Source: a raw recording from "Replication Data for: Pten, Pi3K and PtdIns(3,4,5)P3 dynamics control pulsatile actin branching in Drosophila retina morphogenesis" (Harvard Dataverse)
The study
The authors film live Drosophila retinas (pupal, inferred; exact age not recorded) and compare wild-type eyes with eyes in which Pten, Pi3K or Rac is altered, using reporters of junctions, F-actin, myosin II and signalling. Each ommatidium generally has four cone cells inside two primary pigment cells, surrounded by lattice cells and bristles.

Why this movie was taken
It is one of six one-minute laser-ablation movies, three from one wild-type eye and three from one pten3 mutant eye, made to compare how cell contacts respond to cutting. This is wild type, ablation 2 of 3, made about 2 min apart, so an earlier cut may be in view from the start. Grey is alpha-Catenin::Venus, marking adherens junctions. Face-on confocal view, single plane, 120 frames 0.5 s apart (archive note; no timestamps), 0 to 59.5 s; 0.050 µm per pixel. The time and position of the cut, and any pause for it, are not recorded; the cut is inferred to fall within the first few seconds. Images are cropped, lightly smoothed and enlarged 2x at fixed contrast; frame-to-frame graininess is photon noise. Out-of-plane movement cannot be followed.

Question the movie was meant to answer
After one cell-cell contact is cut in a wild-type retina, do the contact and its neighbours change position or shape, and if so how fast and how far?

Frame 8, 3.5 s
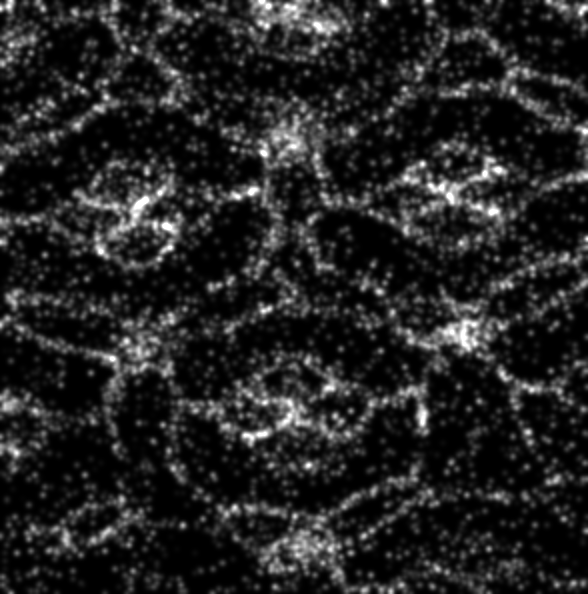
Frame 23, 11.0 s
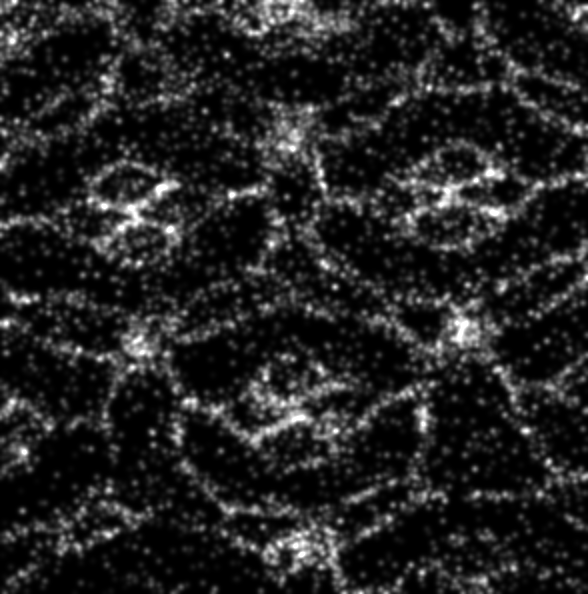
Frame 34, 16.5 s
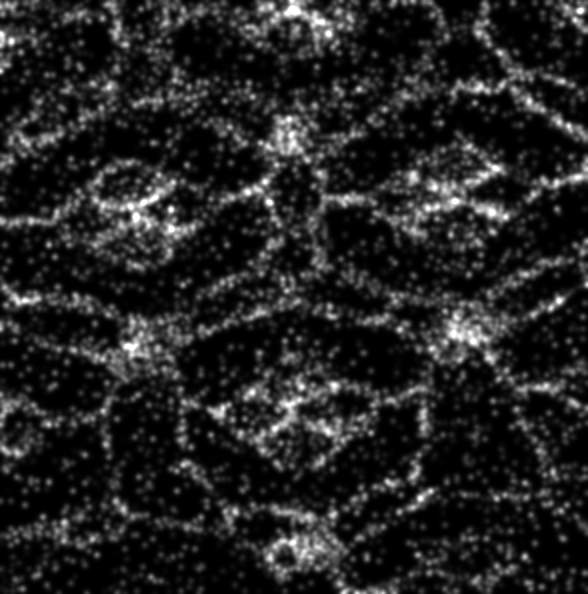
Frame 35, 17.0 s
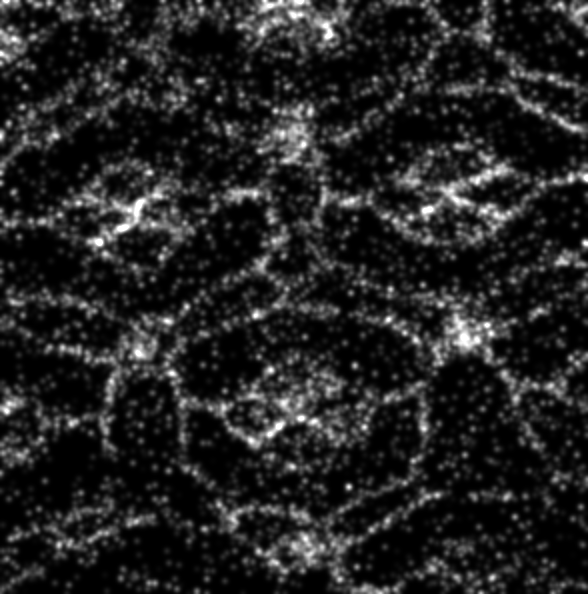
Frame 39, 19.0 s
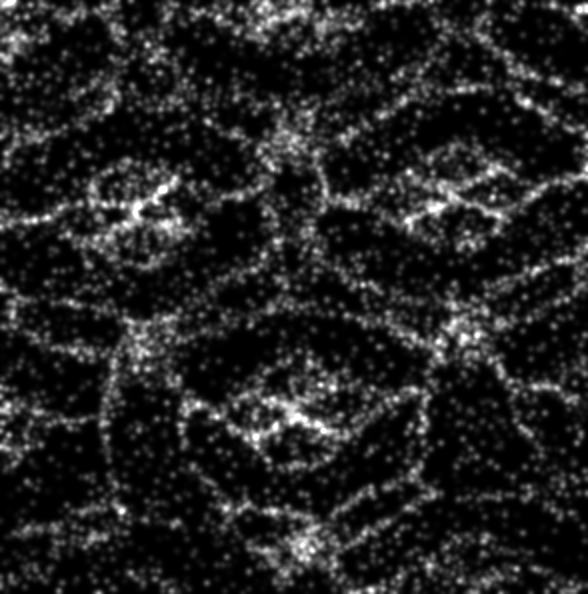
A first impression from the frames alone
Recoil is close to logarithmic in time, with no true plateau. Widths in the notes are 0.9 µm before the cut, then 1.2, 1.7, 1.9, 2.1 and 2.4 µm at 3.5, 11, 17, 28 and 59.5 s. With the cut at about 1.5 s, the added width is 0.3, 0.8, 1.0, 1.2 and 1.5 µm. It rises almost linearly with the logarithm of elapsed time, by about 0.36 µm per e-fold, within the 0.1 µm uncertainty. A single exponential fitted to the fast phase would level off well before 2.4 µm. If the older right-hand cut had the same amplitude and was about 2 min old, the same law predicts roughly 0.15 µm of widening in this minute; about 0.2 µm was measured. This is inference: it could mean a broad spectrum of relaxation times (cortex yielding, junction turnover) rather than one spring and one dashpot. Two exponentials may fit equally well, and the earliest point depends on the unknown cut time.

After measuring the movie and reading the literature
Cut gap keeps opening; logarithmic law not established
After one cell contact in a fly eye was cut, the gap opened fast and then kept creeping wider through the minute; more than one relaxation time is needed, but this movie cannot tell a logarithmic law from two ordinary relaxation times, and a two-speed recoil is already published for the fly wing.

First, what could not be settled. Deciding between a logarithmic law and a few relaxation times needs the cut time and the interval between movies, and neither is recorded. The several-minute comparison I tried changes its answer with that interval: log overshoots at 120 s but fits the right compartment almost exactly at 90 s. Two exponentials fitted to the first minute also extrapolate badly.

What is seen: in this one wild-type cut, the facing borders spring apart at about 2 s and then creep. The gap above the cut grows from 2.5 to 4.8 µm and at the waist from 1.5 to 5.1 µm, larger than the reader's values. Total width does not plateau in 3 of 3 rows, although the left border nearly stops and the late gain is mostly on the right.

Width is not linear in log elapsed time: the gain per e-fold rises through the minute in 3 of 3 rows. A log with a free offset does fit, as do two exponentials (about 1-2 and 27-29 s) and a stretched exponential; at row 445 a power law beats both log and two exponentials. Simulated two-exponential data were mistaken for log 18 of 25 times. One spring and one dashpot is rejected in 2 of 3 rows.

Across cuts, a single exponential is rejected in at least one row in 3 of 5 fitted cuts, but only 1 of 5 rows in WT contact 1. Of the pten3 cuts one plateaus and one opens after a delay; WT contact 3 opens by only about 0.5 µm. This is no general law, and with one eye per genotype no genotype claim is possible.

Could processing have made it? The files are cropped, smoothed and enlarged, and I averaged over 10-18 rows and about 0.6 s. Model order is essentially unchanged from 0.15 to 1.25 s smoothing, though the fast constant is only loosely known. Spatial smoothing cannot make borders travel tens of pixels, and an uncut compartment stayed constant. Reading width at fixed rows could shape the curve, and I did not track vertices. Any pause at the cut would shift the earliest points.

The nearest paper opened, PMC10843330, already reports in the pupal wing that one exponential fails and a fast and a slow element (about 20 s) suffice. What is left as new is the tissue and the minutes-long creep in one eye. The cause is untested. The source paper could not be read.

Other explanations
(1) A broad, near-logarithmic spectrum as a genuine law. For: fewest parameters for its fit, and good extrapolation if the movies are about 90 s apart. Against: needs an offset comparable with seconds, loses at row 445, overshoots if spacing is 120 s or more, and does not describe pten3 contacts 2 and 3. About 20%, as one form of the preferred family, so it overlaps it.
(2) Geometry. Width is read at fixed rows while oblique borders straighten. For: the preferred model changes with row within one cut. Sole cause about 12%, partial contribution likely; vertex tracking was not done.
(3) One spring and one dashpot with plateau. Rejected in 2 of 3 rows here, but best or tied in pten3 contact 3 (2 of 3 rows) and two rows of WT contact 1 (405 best, 415 within 3 units). About 5% here.
(4) Pull from tissue flow or another recent cut rather than slow recoil. For: the lower central ommatidium shifts several pixels between movies and left and right borders differ. Cannot be excluded for the slow phase.
(5) Drift, focus, bleaching. Drift corrected, brightness flat; the left compartment before its own cut stayed 2.4-2.6 µm for a minute. About 1%.

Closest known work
PMC10843330 (opened, passages read), the nearest: Drosophila pupal wing ablation, where a single exponential cannot account for the displacement and two Kelvin-Voigt elements are used, fast <1 s and slow about 20 s. Same: fly pupal epithelium, failure of one exponential, a slow time of similar size. Different: wing, displacement of the nearest bond, no multi-minute follow-up in the passages read. Left as new: the tissue, and creep of an opened compartment across successive movies (one eye).
PMC7029884 (opened, passages read): stretched monolayers relax by a power law for about 5 s and then exponentially to a plateau at 60 s; no ablation in the passages read.
PMC10366990 (opened, one passage read): embryo recoil protocol expecting about 90 s to include the plateau.
Amnioserosa hole-drilling with power-law recoil is recalled from memory only; searches 17 and 31 did not find it.

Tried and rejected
Rows 412-425 and 455-465: border lost, not fitted. First pten3 tracks collapsed onto one border; contact 1 redone backwards, the call-19 fit to contact 3 discarded. Row 320 of pten3 contact 1 still merges at the start, not used. The uncut upper cell failed as a control in this movie (tracker jumps). A check returned nothing and was replaced. Holdout, fit to the first 30 s: at the waist mean bias was stretched 0.02, power -0.05, log 0.13, two exponentials 0.23, single 0.47 µm; above the cut log -0.03, two exponentials -0.06, single 0.15; in WT contact 1 single did best, -0.06. My first draft used the multi-minute comparison as evidence against log and called WT contact 3 unresponsive; a check overturned both.

